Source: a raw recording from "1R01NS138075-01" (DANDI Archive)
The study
The authors imaged calcium activity of neurons in the anterior cingulate cortex of mice, and recorded behaviour, during five days of mirror exposure, to ask which circuit mechanisms underlie mirror-induced self-directed behaviour.

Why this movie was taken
It is one recording of a collection covering several mice and sessions, and was not chosen for what it shows. A freely moving adult C57BL/6J mouse carries a head-mounted Inscopix nVista one-photon microscope (the file's "two-photon" keyword conflicts with this). GCaMP6f brightens as calcium rises in active neurons. Left: fluorescence at fixed contrast. Right: the same field after light smoothing, with diffuse background (12 px blur) and each pixel's median over the clip subtracted; black is -9.0 and white +74.6 raw units, so steady signal is removed. The clip is 59.45 s (171 frames, about 0.35 s apart, each averaging 7 raw frames taken at about 20 Hz), starting 17 min into a 46 min recording. No motion or bleaching correction was applied, so tissue shifts can mimic changes. Scale is not recorded; the view may be rotated or mirrored. The file does not mark when the mouse faced the mirror, and no behaviour is shown.

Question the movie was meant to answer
Which cells in the field change in calcium signal during this minute, when, and are any changes shared between cells?

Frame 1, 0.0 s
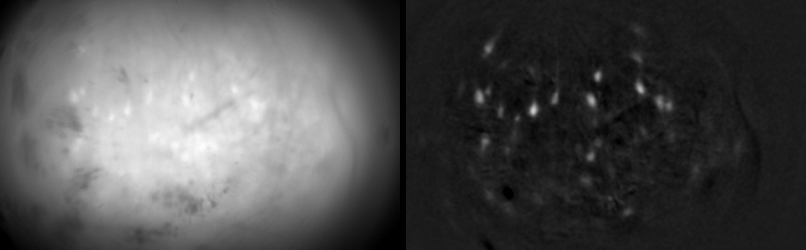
The filmed tissue is anterior cingulate cortex, a midline frontal area in which excitatory pyramidal cells, restrained by local interneurons, combine inputs from other cortical areas and thalamus. When a neuron fires, voltage-gated channels admit calcium, which binds GCaMP6f and brightens the cell body; pumps and buffers then clear the calcium, so a brief burst typically leaves a glow lasting about a second, and repeated firing sustains it. The reporter therefore shows spiking smoothed in time. Which cell types express it here is not stated. The experiment asks how such ensembles behave in a mouse exposed to a mirror, though this clip cannot be tied to any behaviour.

At the outset the network is already active: roughly a dozen or more compact, soma-sized cells, scattered across the field on both sides of the dark, probably vascular, streak, exceed their own clip medians, while many dimmer ones barely do. Two adjacent cells beside the streak's upper end are raised together. Most of these cells lack an equally strong dark partner, which favours calcium over simple sideways tissue movement, although a focus shift or later bleaching could contribute. One frame cannot show whether they began firing together; the speed of their decay will help tell.

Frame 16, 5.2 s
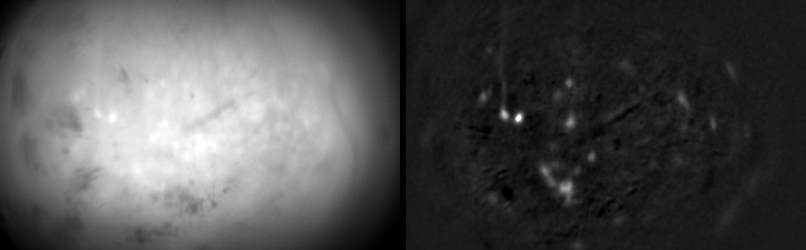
The network first adds to its initial ensemble, then disperses it. While some starting cells already fade, at least six scattered cells, on both sides of the streak and at the far right, rise steeply within the first 0.7 s and peak between 0.7 and 1.4 s. This near-shared onset could reflect common input, though chance or the tissue movement mottling the first frames could contribute. These cells then lose half their signal in about 1.4 s, as expected when firing stops and calcium is cleared. Most stay compact while the field settles, which supports calcium over bleaching or a field-wide shift. Later bursts are more staggered.

One left-hand cell, faint at the outset, is very bright by 2.8 s and still strong at 5.2 s, longer than a single brief burst would usually explain, so it is probably firing repeatedly. By 5.2 s its close neighbour lights up along with a long thin process leaving its soma. This is probably a pyramidal cell's apical dendrite, with calcium perhaps admitted by backpropagating spikes.

Lower down, an irregular patch builds gradually from 1.7 s; overlapping or out-of-focus cells and neuropil could produce it.

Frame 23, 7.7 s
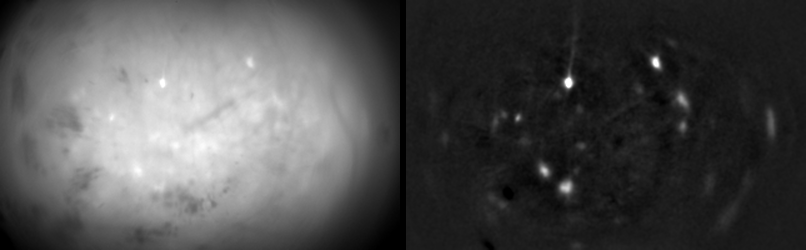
The ensemble keeps handing over, mostly in small, overlapping groups. Between 5.6 and 5.9 s several central cells brighten within a frame or two of each other, then weaken by 7.0 s. Common input or mutual excitation could explain this, but so could chance, and slight tissue displacement may add to the faintest changes. The bright left-hand pair fades over about 2 s as calcium clears. Scaled to its own peak, the dendrite falls to about a quarter by 6.3 s while its soma still holds about 60%, so dimness alone explains its earlier disappearance poorly. In visual cortex too, calcium events run slower in the soma than in the dendrites (PMC6974354).

By 7.0 s a cell beyond the streak and one in the lower patch are bright. A cell above centre, modestly raised at 5.6 s, then flares at 7.3 s and is brighter still at 7.7 s, probably a second, stronger burst. Its process and that of the patch cell run roughly parallel to the earlier one, strengthening the case for aligned apical dendrites of pyramidal cells. The patch now resolves into at least two compact sources, so overlapping cells explain part of it.

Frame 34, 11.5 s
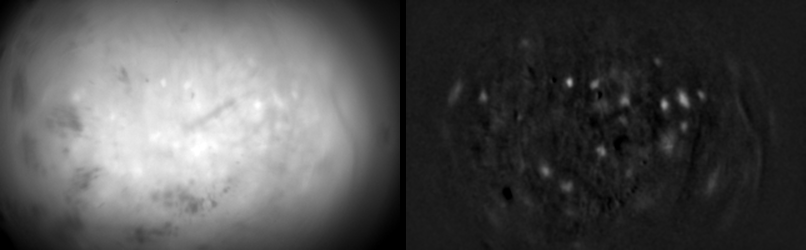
The network moves from a few strongly active cells to a broader, weaker set. The cell above centre stays very bright to about 9 s, then declines over the next 2 s or more, so its spiking probably slows and stops as calcium is cleared. Its dendrite again fades before the soma. The cell beyond the streak declines over several seconds. One lower-patch cell, already falling by 8 s, nearly doubles again at 9.1 s before fading, so renewed firing, not slow clearance alone, prolongs its signal.

In the right-hand pair, both cells brighten together and peak near 8.4 to 8.7 s, a thin process running from the lower one past its neighbour. The lower cell then only fades, while the upper one loses over half its signal and brightens again to 11.2 s. Neighbours can therefore share one burst and not the next.

From about 10 s, modest sources appear around the streak, and by 11.5 s several more are raised, including a compact cell beside that pair. This could reflect shared input, but paired bright and dark edges on the streak at 9.1 to 9.8 s and mottling at 11.5 s reveal tissue movement, so only the compact, unpaired spots are convincing calcium rises.

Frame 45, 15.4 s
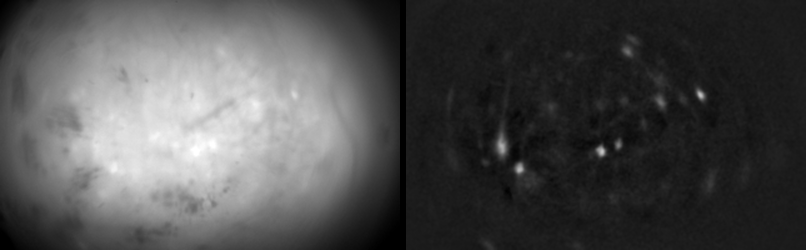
The network contracts from its broad, weak state to a few strongly firing cells that hand over locally. Most cells raised at 11.5 s dim by 14.0 s as calcium clears. Tissue movement peaks around 12.2 to 12.9 s, when mottling and edges appear along the streak, so some faint members of that broad set were probably not real. The strong later rises come after the field settles, so movement explains them poorly.

Just below the streak, three neighbours take turns: one peaks at 13.3 s, another is bright at 14.0 to 14.7 s, and a third, already raised at 11.5 s, flares again by 15.4 s. Excitation passing between them could do this, but so could separate inputs. Two touching sources to their left instead rise and fade together.

A left-hand cell ramps up from 14.0 s, its tapering soma continuing into a long process, strong support for a pyramidal neuron. By 15.4 s a nearby cell joins it, while the cell beside the right-hand pair refires from 14.7 s.

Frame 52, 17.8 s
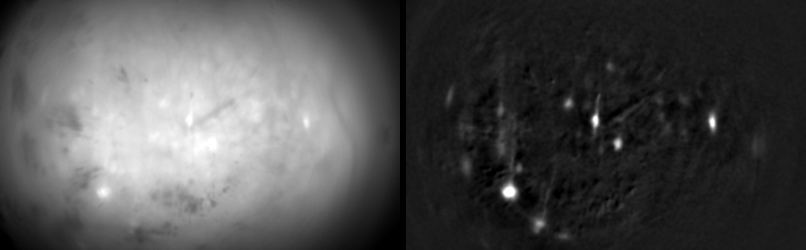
The network replaces most of one active group with another. This is the clearest near-shared onset since the first second. The tapered left-hand pyramidal cell and its process fade by about 16 s, and its neighbour peaks around 16 s and then declines. Below the streak, one cell wanes as its neighbour stays raised.

Between 16.1 and 16.8 s, at least five separated sources begin to rise: one at the streak's lower end, one up and to its left, one far right, and two lower left. Common input could recruit such scattered cells, though chance remains possible. Their courses then diverge: the upper one peaks near 17.1 s, while the streak-end, far-right and brightest lower-left sources climb to 17.8 s, suggesting continued firing. That lower-left source is probably two overlapping cells: a soma on its right side leads, and a second beside it joins from about 17.1 s.

Tissue movement mottles the field at the same time, perhaps because the mouse moves. However, these compact cells keep brightening as mottling eases, which favours calcium. Three show long, roughly parallel processes, consistent with apical dendrites.

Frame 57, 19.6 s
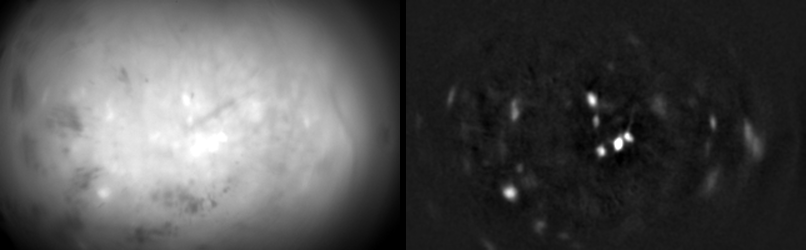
The network hands over again: the group recruited near 16 to 17 s winds down as a compact central group switches on. The streak-end, far-right and lower-left cells decline at different rates, so they probably stop firing separately while calcium is cleared. Their dendrites have largely faded by 18.5 s, before their somata, and the brightest lower-left source is still clearly raised at 19.6 s.

Below the streak, the already active cell strengthens from 17.8 s. Its left neighbour, faint at 18.2 s, climbs steeply from 18.9 s, as a right neighbour and a cell above the streak's lower end also appear. All four are strong by 19.6 s. The first two also fired in turn at 14 to 16 s, whereas the right neighbour is new and the third cell of that earlier series stays quiet. Local order and membership are therefore not fixed, and shared input or mutual excitation could now align these cells. Movement mottling has largely eased, which favours calcium.

Diffuse sources near the right edge rise from 18.9 s too, hinting at wider recruitment, but they could be defocused cells or tissue shift.

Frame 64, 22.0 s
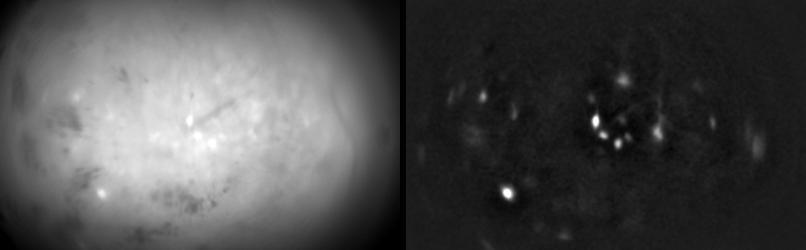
The central group's near-shared activation breaks up cell by cell, so any common drive did not fix how long each neuron fired. The lower-left member of the group is nearly gone by 21.0 s, and the upper and right-hand members fade more slowly. The middle cell stays strong past 21 s, probably through continued spiking.

Neighbours take over. A cell at the streak's lower end, modest at 19.6 s, climbs to a plateau by about 21 s with its process lit. A cell just below it appears from 20.3 s and wanes by 22.0 s. Right of the streak, a cell and its long process emerge from 21.3 s as movement mottling clears, which favours calcium in another pyramidal neuron. A diffuse source above, probably defocused, rises alongside it.

Farther left, one cell flares by 21.0 s, then declines. Of the two overlapping lower-left cells, one keeps fading while the other more than doubles between 19.6 and 21.3 s. Renewed firing of that one neuron fits this better than a focus shift, which should move both together. The diffuse right-edge signals weaken, so wider recruitment remains unproven.

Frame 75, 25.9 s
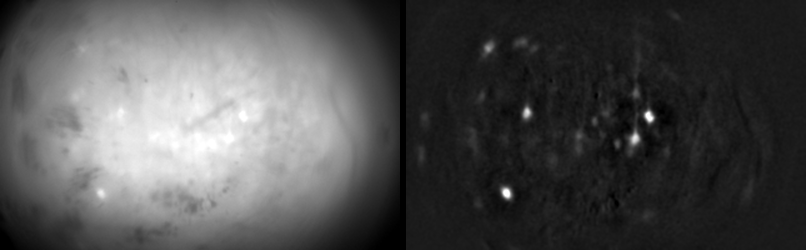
The network lets the central group wind down while separate neurons take over one by one. The streak-end cell and its lower neighbours dim together over about 4 s, and the cell right of the streak also fades. A cell above and left of them gives a useful comparison: it and its process are bright at 23.4 s, but the soma falls to about 40% of its peak in 0.7 s, as a single brief burst would predict, whereas the streak-end cell takes about 1.4 s to halve. Indicator decay alone therefore poorly explains the central group's slower fall; probably their firing tapers, or they had accumulated more calcium.

A left-hand cell builds from 23.8 s. By 25.2 s it is strong with its dendrite lit, as a cell right of the streak, only faint at 24.5 s, flares with processes. That cell's lower-left neighbour follows by 25.9 s, showing another long process, so local excitation or separate inputs are possible. Movement mottling returns then, but both rises are too compact and strong to be shift alone.

The lower-left cell loses about half its signal by 24.1 s and regains most of it by 25.2 s, favouring repeated firing.

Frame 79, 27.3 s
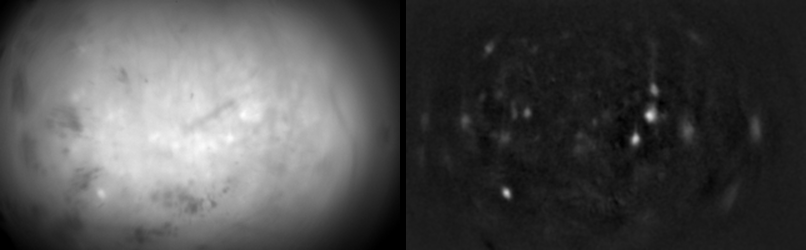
The network lets most of its strong cells wind down, then recruits again on the right. The left-hand cell and the cell right of the streak fade from 25.9 s, though the latter brightens modestly again at 26.9 s. Its lower-left neighbour peaks at 26.2 s, stays near that level to 26.9 s and only then dips, so the two follow related but offset courses, probably with continued spiking in the neighbour. That neighbour loses its process before its soma, as other cells did. The persistent lower-left cell weakens too, probably because its firing slows, although a focus change could help dim several cells together.

By 27.3 s, a compact source appears just above the cell right of the streak with a long process, probably another pyramidal neuron. A broader source to their right rises in the same frame, which could mean shared input or coincidence. Farther right, an elongated source has been raised since about 26.6 s, after mottling eased. Both broad signals may be defocused cells, so they support wider recruitment only weakly.

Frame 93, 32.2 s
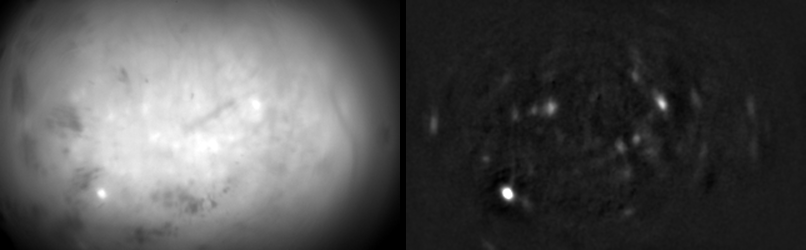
The network keeps one neuron right of the streak firing for seconds, then shifts its strongest activity to the lower left. The neuron right of the streak, lit since 25.9 s, flares again at 28.0 s and at 29.7 s and stays the field's most intense until about 30.4 s, before fading over the next second, so it probably fires in repeated bursts.

The lower-left cell gives equally clear evidence. Its calcium clears almost to its clip median by 30.4 s, then surges by 31.5 s and is among the field's brightest at 32.2 s, conspicuous even in the unsubtracted fluorescence. A renewed, intense spike train probably drives this rise, which the quiet, well-settled field makes hard to attribute to movement.

On the left, neighbours hand over in order: one is brightest at 28.0 s, its right-hand partner flares by 29.0 s and stays strong past 29.7 s, and a third beyond it rises by 31.5 s as both wane. Local excitation or separate inputs could produce this sequence.

Between them and the centre, a few compact sources appear together around 30.4 s and are largely gone about 1 s later, consistent with brief, possibly shared bursts. By contrast, the diffuse central patch appears with mottling at 28.0 and 29.7 s, so movement or refocusing may explain it. Right of the streak, another cell takes over by 31.5 s.

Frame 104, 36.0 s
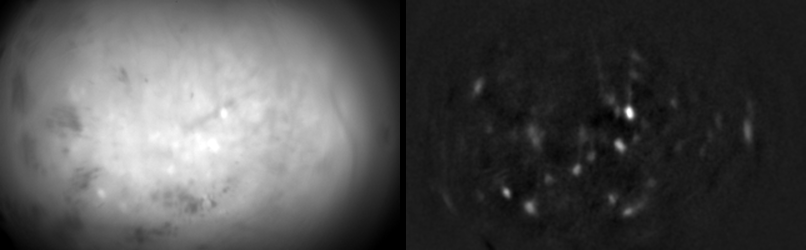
The network shifts its strongest activity from the lower-left cell to the centre, where neurons fire in a staggered series. The lower-left cell stays intense to 33.6 s, then dims over more than 2 s, so its burst probably ends and calcium clears. Its lower-right neighbour appears by 33.6 s and is still raised at 36.0 s.

Just below the streak, one cell surges from faint to very bright between 32.2 and 32.9 s, then stays strong past 34.6 s, suggesting abrupt, then sustained firing. A cell above the streak and several weaker ones toward the right rise with it, so input may be shared. Mottling and a dark streak show tissue movement at this onset and may add to the weaker members, but the two strong rises outlast it.

A cell left of the streak and its process peak near 34.6 s and fade within about 1.5 s, closer to a single brief burst. At the streak, two neighbours appear together by 34.6 s; the left, with its process lit, fades while the right becomes the field's brightest, so any shared drive did not equalise their firing. By 36.0 s, with mottling gone, several weaker central cells appear together, possibly through common input.

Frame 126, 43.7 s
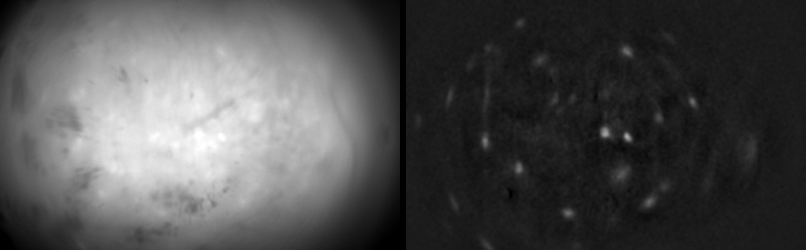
The network clears its central series, then settles into a broad set of moderately active cells. The streak's bright right-hand neuron fades from 36.0 s, and the weaker central group is gone by 37.4 s, as brief, possibly shared bursts would predict. A cell above the streak flares to 37.1 s and halves within 1 s. Farther down, a previously quiet neuron is the field's brightest by 37.4 s and stays intense to 38.5 s, then declines over several seconds, suggesting abrupt, sustained firing that tapers.

The lower-left cell rebursts within one frame at 39.2 s, as tissue movement is only beginning, so calcium is the better reading. By 43.7 s it has sunk to about its own median, part of it below. In the first 16 s it lay well below that median, so near-median levels need not have meant silence: its baseline probably included frequent firing.

After the field settles, a neuron below the streak flares by 42.3 s with its process lit, then dims as its left neighbour brightens, another local handover. A left-hand cell with a long process, probably pyramidal, joins scattered cells by 43.7 s, but shared drive is unproven and blurred sources suggest some refocusing.

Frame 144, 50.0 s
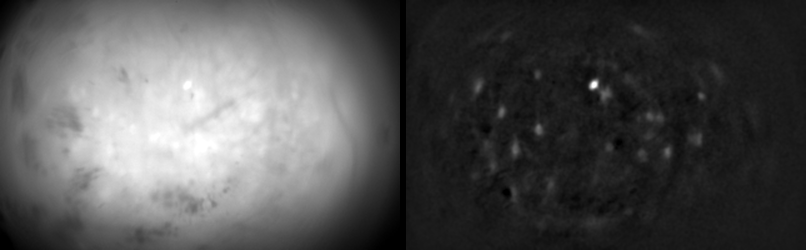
The network lets its broad set fade and concentrates strong firing in a changing few neurons. Below the streak, the bright pair dims, its left cell after a last flare at 45.1 s, as a third neighbour appears by 45.8 s, peaks by 46.5 s and then wanes, another local handover. Above and left of the streak, a blurred rise at 45.8 s yields a bright compact soma with a process, peaking at 46.5 s and largely faded about a second later, as a brief burst would predict; the blur could be overlapping or defocused cells.

A far-right cell and another nearer the centre, both raised since about 45.5 s, rise again from 46.9 s to peak at 47.6 s. A third between them and a cell above the streak brighten in the same interval. This second step is close enough to suggest shared input, though mottling by 47.6 s shows some tissue movement.

Most then weaken, but the cell above the streak, half faded by 48.3 s, surges to become the field's brightest by 49.0 s, its process briefly lit. Tissue movement mottles that frame, yet the soma stays intense at 50.0 s after settling, so sustained spiking is likely. The lower-left cell is again below its median, probably quiet.

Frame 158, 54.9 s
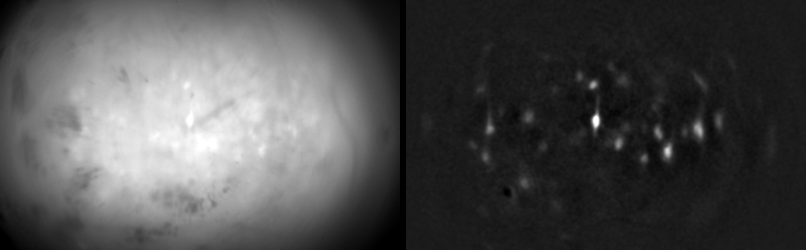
The network relays activity through a tight cluster right of the streak, then recruits neurons on both sides of it. In the cluster, one cell flares at 50.4 s, its lower-left neighbour at 51.1 s, and a third, with its process lit, by 53.2 s, each fading as the next rises. Local excitation or separate inputs could produce this order. A cell just below, still raised from earlier, instead climbs in two steps between 51.8 and 53.9 s, so it probably fires repeatedly.

Two lower-left cells flare together at 50.4 to 51.1 s, one touching the quiet lower-left cell and one below it with a long process. The same two sources rose together near 17 s, which hints at shared input, although slight refocusing could reveal both.

The cell above the streak loses most of its calcium by 53.2 s, then brightens again by 53.9 s, probably a second burst, though movement mottles these frames.

At the streak's lower end, a neuron appears by 53.2 s and becomes the field's brightest by 54.9 s, its process lit. A far-right neuron and a left-hand one, both with processes, join by 54.2 s. All three stay strong after the mottling eases, favouring calcium and possibly shared drive. The lower-left cell remains below its median.

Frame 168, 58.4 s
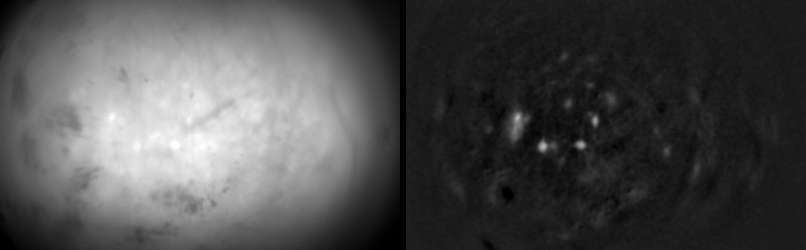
The network winds down the groups flanking the streak and hands activity to neurons left of it. The streak-end cell stays intense to 56.7 s, then dims over the next 1.7 s, so its strong firing probably slackens as calcium clears; its process fades before its soma again. Most right-hand cells weaken steadily over the same interval.

In a touching pair left of the streak, the left cell is up first, at 55.3 s, the right dominates from 56.0 to 57.4 s, and the left returns more strongly by 57.7 s. Local interaction or separate inputs could produce this alternation, although the same two rose within a frame of each other near 13 s, so they do not always take turns. Farther left, one cell flares by 57.4 s and its neighbour by 57.7 s, then an elongated patch builds below them, perhaps a defocused cell or neuropil.

By 58.4 s another compact cell below the streak has surged from near its median. Movement mottles 57.4 to 57.7 s, but these bright signals outlast it, favouring calcium. The lower-left cell remains below its median, probably quiet.

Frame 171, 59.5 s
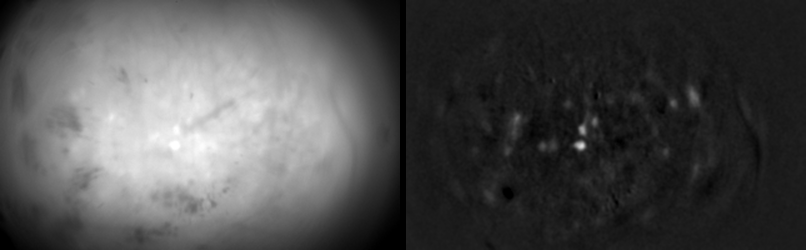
The network ends the clip in another local handover, with firing concentrating just below the streak. The cell that had surged there brightens further to about 59.1 s and stays intense, so it is probably still spiking. Its upper neighbour, barely visible at 59.1 s, flares by 59.5 s with a process lit above its soma. Excitation between them or separate inputs could explain this.

Farther left, the touching pair's left cell loses most of its calcium within about 1 s, ending near its dim partner's level, and the elongated patch fades too. Far right, an elongated source builds and a compact neighbour joins by 59.5 s, but dark edges beside the former suggest that tissue shift contributes.

The lower-left cell remains below its median, probably quiet, although focus drift could contribute. Over the minute, staggered bursts and neighbour handovers predominate; near-shared onsets are occasional, and their common drive remains unproven.

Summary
Cingulate neurons fire in bursts. Each burst admits calcium, GCaMP6f brightens, and the glow fades as calcium is cleared, typically halving in about 1 s here. Over this minute, the network kept activity sparse and passed it among changing cells. About a dozen cells were raised at 0.0 s, and at least six scattered ones rose together within 0.7 s, then faded. Several more began rising together at 16.1 to 16.8 s, followed by a compact central group by 19.6 s, which broke up cell by cell. Activity alternated between a few intense cells (25.9 s) and broader, weaker sets (11.5 and 43.7 s). The lower-left cell, quiet for the first 16 s, burst repeatedly, strongly near 21, 25 and 32 s, and lay mostly below its median from about 44 s. A cell right of the streak also rebursts, at 26.2, 28.0 and 29.7 s. Neighbours handed over around the streak at 50.4 to 53.2 s and below it at 59.5 s. Aligned processes lit with many somata, probably apical dendrites of pyramidal cells. Recurrent excitation, inhibition or outside inputs could shape these sequences; the movie cannot separate them.

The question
Partly answered. About 90 of 98 compact sources show a clear onset, and the strong ones can be timed to within a few frames: the tapered left-hand cell at 15.4 s, the lower-left cell and the pair right of the streak at 25.9 s, and the pair below the streak at 59.5 s. Changes are sometimes shared, most clearly at 0.3 to 0.7 s, 16.1 to 16.8 s and 18.9 to 19.6 s, but time courses usually diverge, and no field-wide calcium event appears. The largest onset clusters, six to eight sources within 0.7 s, are no larger than time-shifted traces produce, so chance can explain their size. Tissue shifts stay below one pixel, but faint or diffuse changes in mottled frames (12.2 to 12.9 s, 57.4 to 57.7 s) may still be movement or defocus. Without behaviour, none can be linked to the mirror.

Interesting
1. The lower-left cell lay below its own median for the first 16 s and mostly from about 44 s, between which it burst repeatedly. It may alternate between active and quiet states lasting tens of seconds. Moderate to good confidence: its dark level stays steady while the tissue shifts, so sideways displacement explains it poorly, though slow focus drift is not excluded and an overlapping neighbour contributes at 16 to 22 s. Demix and motion-correct the full 46 min and align its trace with behaviour.

2. Neighbours often fired in turn (13 to 15 s, 50.4 to 53.2 s, 55.3 to 57.7 s). This could reflect local excitation, inhibition or separate inputs. Low confidence that it is special to neighbours: close pairs with lags of 0.7 to 2.1 s outnumber shuffled identities for strong onsets (40 against about 25), but not when weaker ones are included, distant pairs show a smaller excess, and a clip from another mouse showed no consistent excess. Extract demixed traces from whole recordings, compare lags with shuffled data, then stimulate single cells optically.

3. Processes often dimmed before their somata (6.3 s, 9 s, 18.5 s). Thin dendrites may clear calcium faster, as calcium events are slower in the soma than in dendrites of visual cortex (PMC6974354). Moderate confidence, since the gap remains after scaling each to its own peak, though the processes are faint. Compare decays of soma and dendrite using two-photon imaging.

